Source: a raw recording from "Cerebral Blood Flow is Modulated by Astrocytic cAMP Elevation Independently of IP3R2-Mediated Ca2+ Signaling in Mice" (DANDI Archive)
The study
The authors ask whether a rise in cAMP in astrocytes, which wrap brain vessels, changes vessel diameter, and whether that needs calcium release through IP3R2. bPAC, a bacterial enzyme that makes cAMP under blue light, was expressed in mouse cortical astrocytes by AAV.

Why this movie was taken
It is one of several recordings of bPAC and control mice given a 25 ms blue-light pulse; it was not chosen for what it shows and may be uneventful. This is a bPAC mouse (male, 10 weeks, C57BL/6j, ketamine-xylazine), somatosensory cortex seen from above with a one-photon macroscope. Left: fluorescence of a red astrocytic calcium indicator (brighter when calcium rises); vessels are dark, single cells unresolved. Right: smoothed change from the first 14 s (mid-grey none, white brighter, black dimmer; -45.5% to +45.5%). Blood volume, movement and bleaching also alter brightness; neither motion nor bleaching was corrected. Clip 0 to 89.4 s, 150 frames, 0.6 s apart, each averaging 3 raw frames (255-704 of 1600). The pulse is expected at about 14 s, inferred from the study's other recordings; it is not stored or clearly visible here. Fixed contrast, gamma 0.7 (left). Scale not recorded; view may be rotated or mirrored.

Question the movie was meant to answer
Does astrocyte calcium fluorescence change after the blue-light pulse in a bPAC mouse and, if so, when, where and in which direction?

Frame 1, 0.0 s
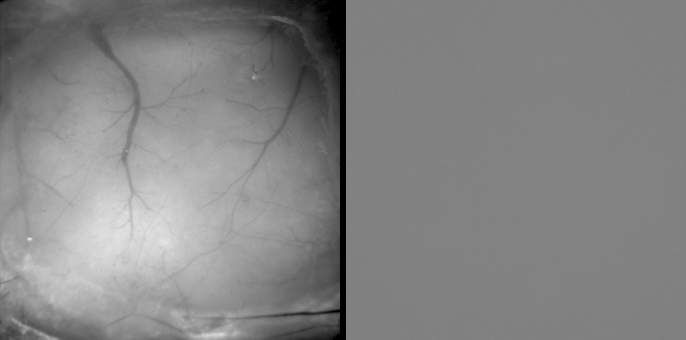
Astrocytes of the somatosensory cortex tile the tissue beneath this window and press their endfeet against the vessel walls, where ions and messengers they release can alter vessel tone. Their calcium comes largely from the endoplasmic reticulum: Gq-coupled receptors, driven for example by noradrenaline, generate IP3, which opens IP3R2 channels. cAMP is a separate messenger, normally made by the cells' own adenylyl cyclases. In other cells it can promote calcium release, for instance when PKA sensitises IP3 receptors, but whether it does so in astrocytes is the open question. Here bPAC lets a brief blue pulse raise cAMP without engaging a receptor, and the red indicator reports whether calcium follows.

For now the astrocyte population is at rest, as the featureless change map shows no patch of cells departing from its baseline calcium. Ketamine-xylazine probably helps, since it suppresses the arousal-linked noradrenaline release that drives widespread astrocyte calcium in awake mice. The indicator glows throughout the cortex, and its unevenness probably reflects expression and illumination rather than different calcium levels. Branching surface vessels stand out dark because blood carries no indicator and haemoglobin absorbs light, so a later change in blood volume could also dim or brighten the tissue.

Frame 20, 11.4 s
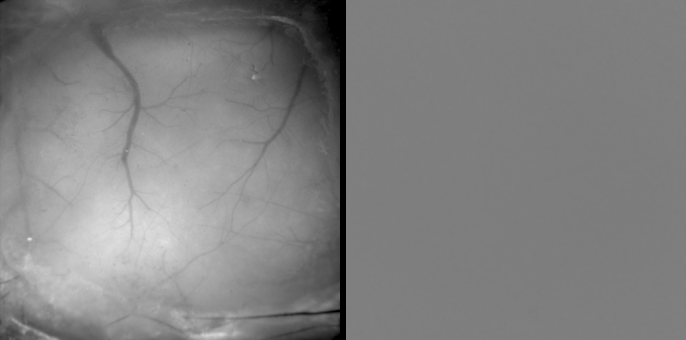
The astrocytes stay at rest through these eleven seconds, with no patch of cortex raising or lowering its calcium against its neighbours. The change map slips only very slightly and evenly from just above to just below its baseline, with no origin, spreading front or relation to the vessels. A slow, uniform decline of this kind is probably indicator bleaching under steady illumination, although a small shared fall in calcium or a slight rise in blood volume cannot be excluded. The surface vessels keep their visible width and course, so there is no sign of a large vascular change either.

The pulse is not expected until about 14 s, so bPAC should still be largely inactive and cAMP set by the astrocytes' own cyclases and phosphodiesterases. This quiet stretch is therefore the reference: a calcium response would have to depart from this shallow drift in speed, size or pattern.

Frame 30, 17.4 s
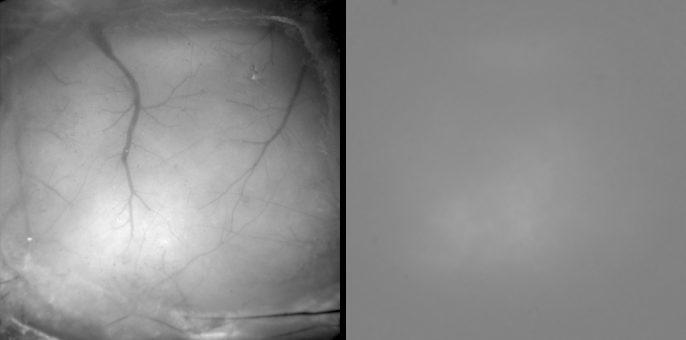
The astrocytes now leave rest: a broad population probably raises its calcium together, around the terminal branches of the central surface vessel and into the tissue between the two main vessels. The signal is on its baseline drift at 14.4 s, first lifts by about 1% in the strongest area at 15.6 s, clearly rises at 16.2 s and reaches roughly 10% at its strongest by 17.4 s, with a much fainter patch near the upper window edge. This fast, patterned rise runs against the earlier slow drift, so bleaching cannot explain it. Blood leaving the tissue could also brighten it, but the visible vessels do not clearly narrow.

The onset, between one and a half and two seconds after the expected pulse, is too late for a 25 ms light artefact, if that timing holds. It would suit bPAC building up cAMP until stores release calcium, perhaps through sensitised IP3 receptors. Other bPAC recordings begin to rise within about half a second of this time, while two comparison mice given the same pulse do not rise, so a spontaneous event is unlikely; an indirect route, such as noradrenaline released downstream, remains possible. The strongest area overlaps the brightest tissue, so expression or light delivery may shape where the response appears.

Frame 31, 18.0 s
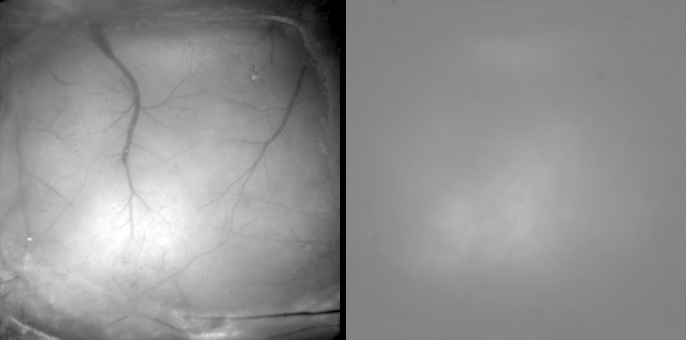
The astrocytes' calcium rise is accelerating: in 0.6 s the strongest signal goes from roughly 10% to about 18% above baseline, still around the central vessel's terminal branches and toward the second vessel. The fainter patch near the upper window edge strengthens at the same time, and the tissue between lifts slightly. The areas that led the rise gain most, without a visible front travelling outward, so many astrocytes are probably loading their cytosol in parallel rather than passing a wave from one starting point. A shared trigger would do this, either bPAC-made cAMP across the lit tissue or a diffuse modulator such as noradrenaline.

The steepening fits calcium-induced release, in which calcium already freed helps open more IP3 receptors, though staggered recruitment of cells would look similar when single cells are unresolved. The visible vessels keep their calibre, so blood volume is an unlikely main cause, although capillary changes would go unseen.

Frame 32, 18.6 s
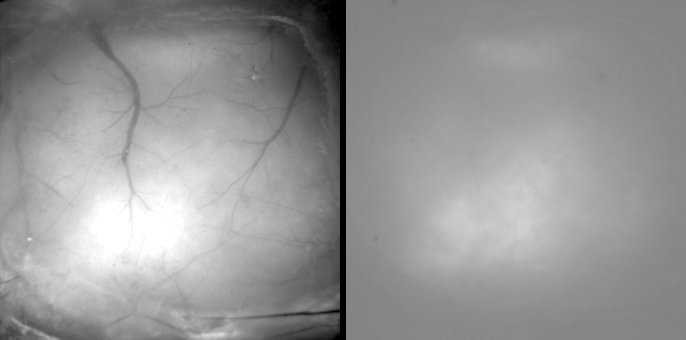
The astrocytes are still loading calcium, with no sign yet that pumps are balancing release: the strongest signal climbs from roughly 18% to about 27% above baseline. That step is about a fifth larger than the last, and the gain averaged over the window grows by a similar fraction, so release is still speeding up, though less steeply than at onset. The leading areas on either side of the central vessel's terminal branches gain most, while tissue toward and beyond the second vessel and the patch near the upper window edge lift together. This again favours a shared trigger over a travelling wave; the uneven gain could reflect local differences in bPAC or indicator expression, light dose or store release.

A drop in blood volume large enough to explain this would probably show as narrowing, yet the main vessels keep their calibre. The fading terminal branches lie where the display saturates, so their loss is not evidence of constriction. Whether cAMP drives the release still cannot be told from this recording alone.

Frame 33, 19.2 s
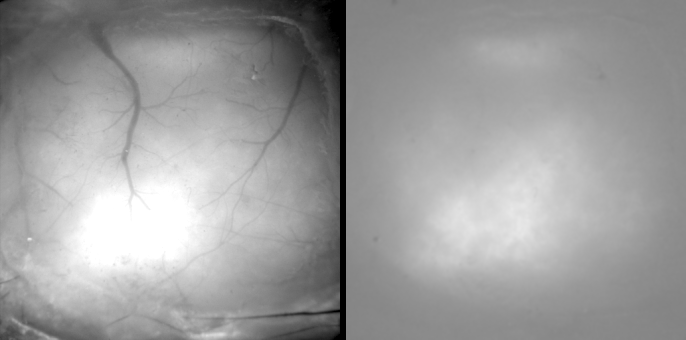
The astrocytes' net calcium release continues at nearly the same pace: the strongest signal climbs from roughly 27% to about 36% above baseline, another step of about nine points. With no slowing yet, release still outpaces SERCA reuptake and extrusion, and neither the stores nor the indicator seems to be nearing its limit. The steady steps make runaway calcium-induced release less evident than at 18.0 s; many cells at different stages of their own rise could add up to a similar straight climb.

The same two areas beside the central vessel's terminal branches still lead, and the tissue between them fills in. Cortex toward and beyond the second vessel also gains, probably from weaker local responses plus light scattered from the strongest area. The pattern deepens more than it travels, which keeps a shared trigger likelier than a wave. The main vessels still show no clear calibre change, so any vascular effect of this calcium is not visible yet.

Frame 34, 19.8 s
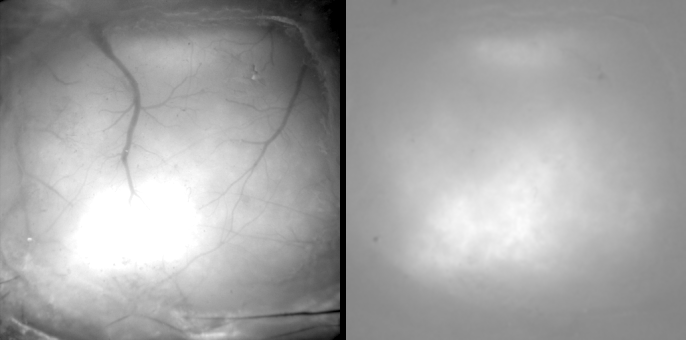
The astrocytes are still releasing calcium faster than they clear it, but the climb may be starting to ease where it is strongest. There the signal goes from roughly 36% to about 43% above baseline, a step of about seven points after two of eight to nine, while the gain averaged over the window is almost unchanged. Emptying stores, calcium inhibiting IP3 receptors at high levels, or faster SERCA uptake could each produce such slowing in the hottest tissue. One smaller step is weak evidence, however, and the strongest area is now close to the top of the map's range, so later flattening there could be a display limit.

Cortex around the core and toward the second vessel keeps gaining, and the two leading areas beside the central vessel's terminal branches are merging. They brighten in place rather than sending out a front, as expected if many astrocytes answer one trigger with different strengths. The endfeet probably share this calcium, yet the main vessels show no clear calibre change.

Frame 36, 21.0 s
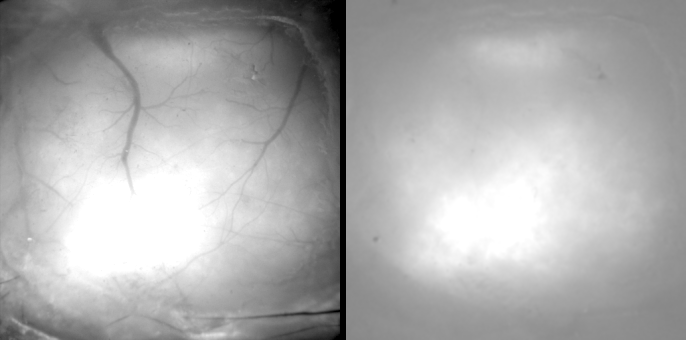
The astrocytes are still gaining calcium, and the two leading areas beside the central vessel's terminal branches have joined into one core. Its signal begins to pass the top of the map's range, about 45% above baseline, by 20.4 s and does so over a much larger area at 21.0 s, so its true peak can no longer be read and the easing suspected at 19.8 s cannot be tested there. Around it, cortex toward and beyond the second vessel keeps climbing, though by smaller steps than before, so release still outpaces SERCA uptake and extrusion across much of the population. The core's apparent spread is mostly flanking tissue reaching the same limit, not a calcium wave.

The patch near the upper window edge keeps climbing too, from about 19% at 19.8 s to about 25%, a gain close to that of the cortex beyond the second vessel. Its astrocytes therefore share the time course of the rest and differ mainly in size of response, as weaker bPAC or indicator expression or less light would give. The visible main vessels still keep their calibre.

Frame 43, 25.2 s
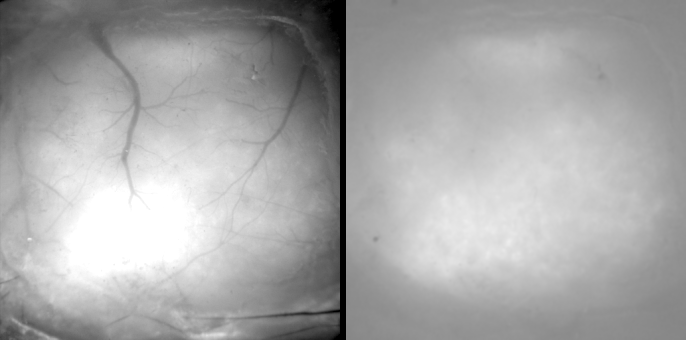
The astrocytes pass their calcium peak and clearance takes over. The core stays above the map's range, widest around 21.6 to 22.2 s, begins to shrink by 22.8 s, and by 25.2 s reads roughly 35% above baseline. The fall is a few seconds long and happens in place, as the rise did. Cortex toward the second vessel and the patch near the upper window edge decline more gently, so the response becomes spatially flatter. Faster loss where calcium was highest is expected if pumps such as SERCA work harder there, and if high calcium closes IP3 receptors or stores run low.

In neurons expressing bPAC, cAMP-gated currents after a 50 ms flash peak in about a second and then halve in about 10 s (PMC8522238). If astrocytes resemble them, cAMP would still be partly raised while calcium falls, suggesting self-limited release. Increased blood volume could add to the dimming, but the main vessels do not clearly widen. The terminal branches reappear, confirming that saturation had hidden them.

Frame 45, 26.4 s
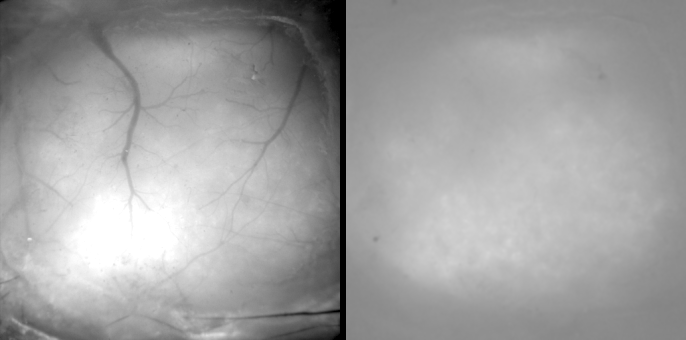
The astrocytes keep clearing calcium across the whole responding area. The strongest region around the central vessel's terminal branches falls from roughly 35% to about 27% above baseline in 1.2 s. That is about half the speed of the earlier rise, as expected when uptake by SERCA and extrusion across the plasma membrane must outpace any release that continues. Cortex toward the second vessel and the patch near the upper window edge also decline, by less, so the regional differences keep shrinking.

The fall has no visible sweeping front: small brighter spots within the core dim where they are. Their persistence between frames argues against camera noise, and they may be astrocytes or small groups with more lasting release, although uneven indicator could contribute. Such a shared, in-place decline suggests that each cell ends its own response. The main vessels keep their calibre, but greater capillary blood volume could still add to the dimming.

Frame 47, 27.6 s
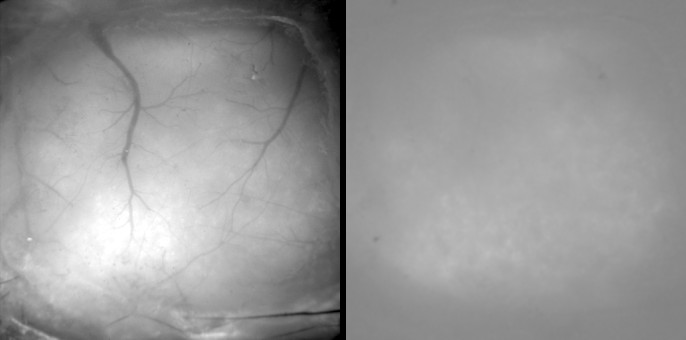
The astrocytes keep clearing calcium without slowing: the strongest signal falls from roughly 27% to about 19% above baseline, nearly the same step as over the previous 1.2 s. If pumps alone were emptying the cytosol at a rate proportional to the remaining calcium, the fall should ease as the signal drops. A steady fall instead suggests that release is still shutting down while SERCA and plasma-membrane extrusion continue, or that capillaries are filling with blood and adding to the dimming. The main vessels show no clear widening, so that second possibility remains untested.

Cortex toward the second vessel and the patch near the upper window edge fall with the core, and that patch is now barely distinct from its surroundings. The small brighter spots beside the central vessel's terminal branches fade in place, so recovery still looks local to each group of cells. Calcium remains above baseline across most of the responding area.

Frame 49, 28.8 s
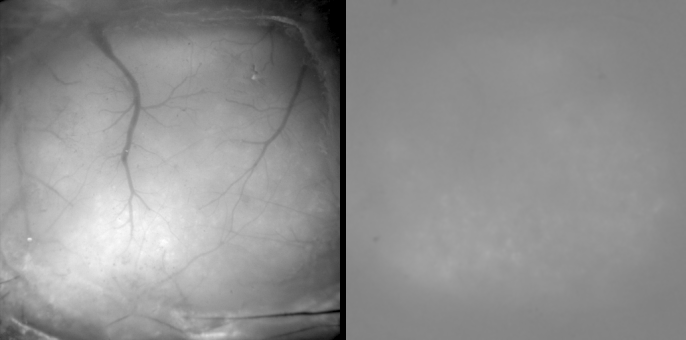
The astrocytes are close to restoring resting calcium. The strongest signal falls from roughly 19% to about 12% above baseline, a slightly smaller step than the previous two, but the fall averaged over the window is as fast as before, so clearance has not slowed across the population. Easing confined to the hottest tissue could mean that release has largely stopped there and SERCA and plasma-membrane pumps work on less calcium. The sustained fall elsewhere could mean release is still shutting down, or that blood is adding to the dimming.

As the diffuse signal drains, a few small spots beside and just beyond the central vessel's terminal branches keep their positions and stand out from their neighbours. They are probably single astrocytes or small groups still releasing calcium or clearing it later, so recovery seems to differ from cell to cell, although locally stronger indicator could also leave such spots. Cortex between the main vessels and near the upper window edge is about 5 to 8% above baseline. The main vessels keep their calibre, so calcium clearance remains the simpler reading of the dimming, with a capillary contribution still possible.

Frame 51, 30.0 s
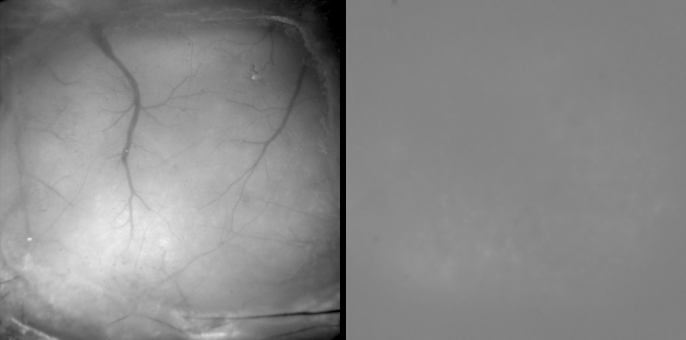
The astrocytes have cleared most of the calcium signal that built up about ten seconds ago. The strongest signal falls from roughly 12% to about 6% above baseline, and cortex between the main vessels and near the upper window edge is now within a few percent of rest. The fall averaged over the window also slows for the first time, from about four points to about three in 1.2 s. That is what is expected when release has largely ended and SERCA and plasma-membrane pumps work on less and less calcium, although the indicator's own unbinding could also shape it.

The same few spots beyond the central vessel's terminal branches remain, fading in place with no new ones appearing, so no second round of release is visible. If bPAC-made cAMP is still raised, it is not sustaining high calcium. The main vessels keep their calibre.

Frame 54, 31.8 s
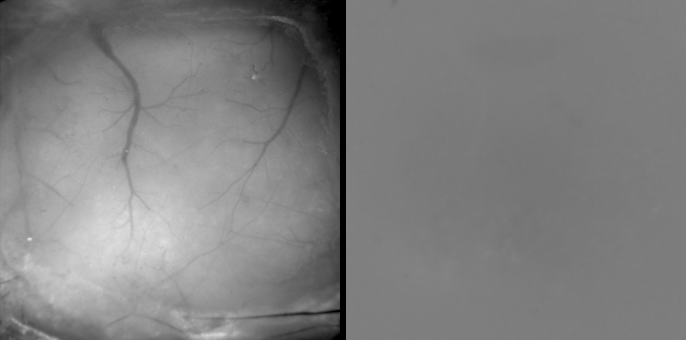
Astrocyte fluorescence is back to its resting level about ten seconds after the peak. The strongest signal, beyond the central vessel's terminal branches, falls from roughly 6% to no more than about 1% above baseline, and the small lingering spots there are faint, without a new burst.

The cortex between the main vessels, meanwhile, slips about 3% below baseline by 31.8 s, and a faint dim patch appears near the upper window edge, where astrocytes had also responded. The signal runs through baseline without pausing, and the dip deepens over successive frames with a pattern of its own, so bleaching probably contributes without explaining it. SERCA and plasma-membrane pumps may briefly pull calcium below rest once release stops, or small vessels may be holding more blood, which dims fluorescence from the tissue beneath them (PMC12119086). The visible vessels do not clearly widen, so these cannot yet be separated. If blood volume is rising, some of the late calcium decline was overestimated.

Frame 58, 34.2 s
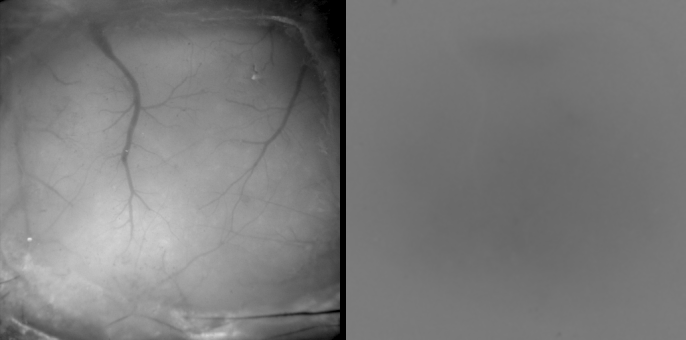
The cortex now drops well below its resting signal, so this is more than the tail of recovery. Between the main vessels and in the former calcium core the indicator reaches roughly 7 to 8% below baseline, and the tissue between the vessels loses nearly five of those points in 2.4 s. The astrocytes around the central vessel's terminal branches lose their last lingering spots and join the dip. The decline is steady and more than ten times faster than the early drift, and comparison mice given the pulse show only a slow slide at this time, so bleaching can explain only a small part.

The dip is deepest beside the central vessel's terminal branches and repeats much of the earlier calcium pattern, including the patch near the upper window edge, so it seems to be a consequence of the response. One possibility is that SERCA and plasma-membrane pumps, with stores partly emptied, draw calcium below rest. Another is that small arterioles and capillaries fill with blood where astrocytes responded, since haemoglobin absorbs the light. The main vessels do not widen measurably, and a faint line along the central vessel dims less than its surroundings, so dilation of that vessel is not shown.

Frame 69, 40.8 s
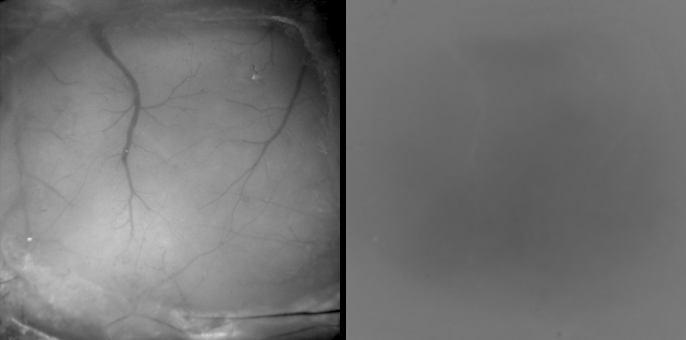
The cortex keeps sinking below its resting signal but more slowly: the deepest tissue goes from roughly 8% to about 12 to 13% below baseline in 6.6 s, well under half the pace of the preceding seconds. The process behind it is probably nearing a balance. The dip still mirrors the former calcium response, deepest beside the central vessel's terminal branches and strong between the main vessels. That overlap fits astrocytes whose pumps hold calcium below rest while stores refill, perhaps with cAMP still raised.

It would equally fit capillaries and small arterioles holding more blood where astrocytes responded most, since haemoglobin absorbs the light; in other work, such volume changes take seconds to build. The main vessels show no clear widening. The central vessel's relatively brighter line may mean only that little indicator signal comes from the lumen, so it does not establish constriction. Bleaching probably adds a small, broad share.

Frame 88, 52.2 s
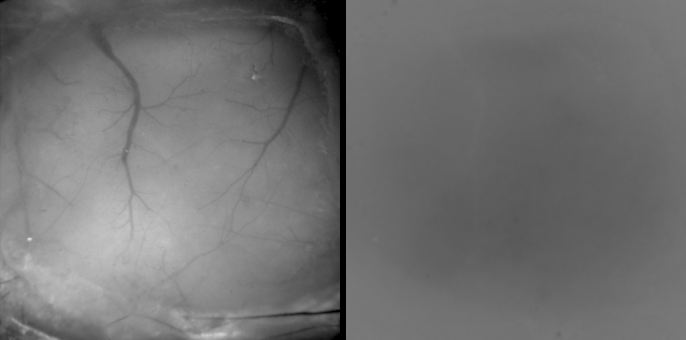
The former calcium core has settled into a plateau below rest rather than recovering: the tissue from the central vessel's terminal branches to between the main vessels stays about 12 to 13% below baseline for these eleven seconds, losing less than half a point. The balance suspected at 40.8 s therefore looks real, and no astrocyte group visibly starts a second calcium release. Cortex beyond the second vessel and near the window margins, which responded less, sinks by up to about one point over the same time.

A level held this long needs a lasting cause. Astrocytes may be keeping cytosolic calcium low while SERCA refills their stores, perhaps with IP3-driven release still damped, or small vessels may be holding extra blood. Raised cAMP could sustain either, but this recording shows neither cAMP nor capillary volume. The outer decline is probably bleaching, which should reach the core too, so a slight recovery may be hiding it there. The main vessels keep their calibre, and the faint line along the central vessel is about as strong as at 40.8 s.

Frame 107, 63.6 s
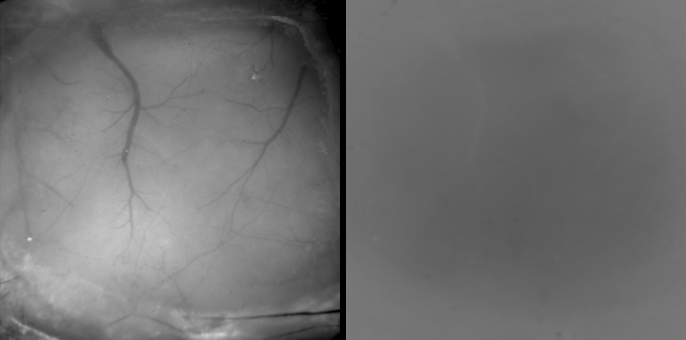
The former calcium core holds its low plateau for another eleven seconds: the tissue from the central vessel's terminal branches to between the main vessels stays about 12 to 13% below baseline, if anything a fraction of a point higher, and no group of astrocytes starts a second calcium release. The depressed state has now outlasted the whole calcium rise and fall. It therefore needs a slow process, such as astrocytes holding calcium low while stores refill, or small vessels keeping extra blood. If cAMP falls as fast here as in neurons, halving in about 10 s (PMC8522238), little should remain, so it would have to act through something slower. Cortex toward the window margins still slips slightly, which fits a broad share of bleaching.

The tissue does not shift measurably under the window, so the faint lines along the central and second vessels are not movement. They are parts of the field that dim less than the tissue around them, and small changes in their strength are not a vascular trend. Neither main vessel clearly changes calibre.

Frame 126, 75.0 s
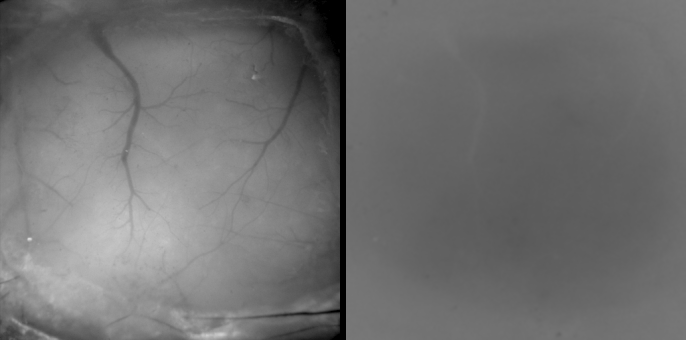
The former calcium core stays depressed, still about 12 to 13% below baseline, and no astrocyte group releases calcium again. About a minute after the expected pulse, the system shows one calcium rise followed by a long low plateau, not repeated oscillations. Cortex beyond the second vessel and at the window margins, however, loses roughly another half point. Comparison mice slide in the same slow way without any response, so this outer loss is probably bleaching. For the core to stay level against it, its low calcium or extra small-vessel blood is probably beginning to recover.

The lines along the central and second vessels persist. Both vessels dim less than the tissue around them, as expected if the loss arises mainly in parenchyma and the lumen contributes little indicator signal; similar lines appear in the comparison mice as their tissue fades, so they need no vascular response. Widening of these vessels should darken them instead. Slight narrowing could also brighten them, but neither visibly changes calibre.

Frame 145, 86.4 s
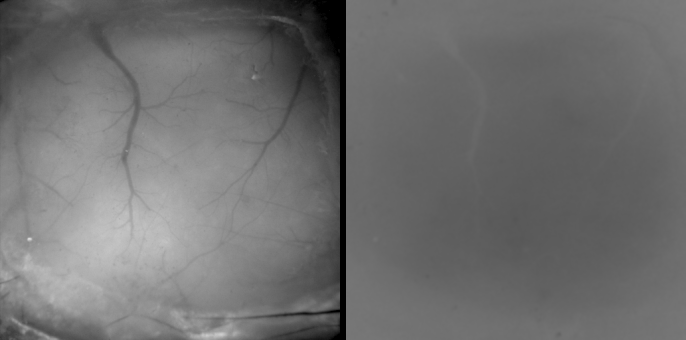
The former calcium core holds its low state to 86.4 s without recovering toward rest. From the central vessel's terminal branches to between the main vessels it stays about 12 to 13% below baseline, and no astrocyte group releases calcium again. If bPAC triggered the earlier rise, the cells did not respond with oscillations: one release lasted roughly fifteen seconds, and the depression after it has lasted more than three times as long. Cortex that responded less keeps slipping, so the core stands out less from its surroundings, as slow bleaching with a partial recovery in the core would give.

Store refilling alone would probably be easing by now, so much lowered calcium would need continuing restraint. Extra blood in small vessels is at least as plausible, and bleaching may add a share. The lines along both main vessels have strengthened slightly since 75 s, but neither vessel visibly changes calibre and such lines also grow in comparison mice, so they probably reflect fading tissue. Those mice show no calcium rise after the same pulse, which favours bPAC as the trigger; only a separate blood-volume signal could show what sustains the dip.

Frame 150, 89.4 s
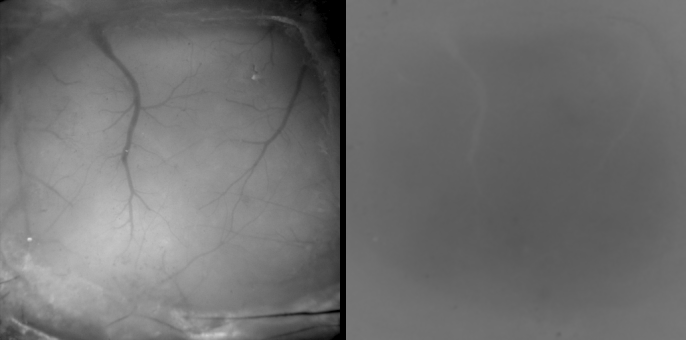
The cortex does not visibly change over these last three seconds: the deepest tissue, from the central vessel's terminal branches to between the main vessels, stays about 12 to 13% below baseline, and no astrocyte group releases calcium again. The lines along both main vessels keep the strength they had at 86.4 s, and neither vessel visibly changes calibre.

The recording therefore ends with the system still displaced from its starting state. Astrocyte fluorescence began to rise between one and a half and two seconds after the expected pulse, strongest around the central vessel's terminal branches, peaked near 22 s, returned to baseline by about 32 s and then settled below it. The rise is most simply read as shared calcium release, probably set off through bPAC-made cAMP, since comparison mice given the pulse lack it. The lasting dip could be lowered calcium, extra blood in small vessels, bleaching or a mixture. In the last half-minute or more the outer cortex kept fading while the core did not, which hints at a slow recovery there, but the movie ends before it could be confirmed.

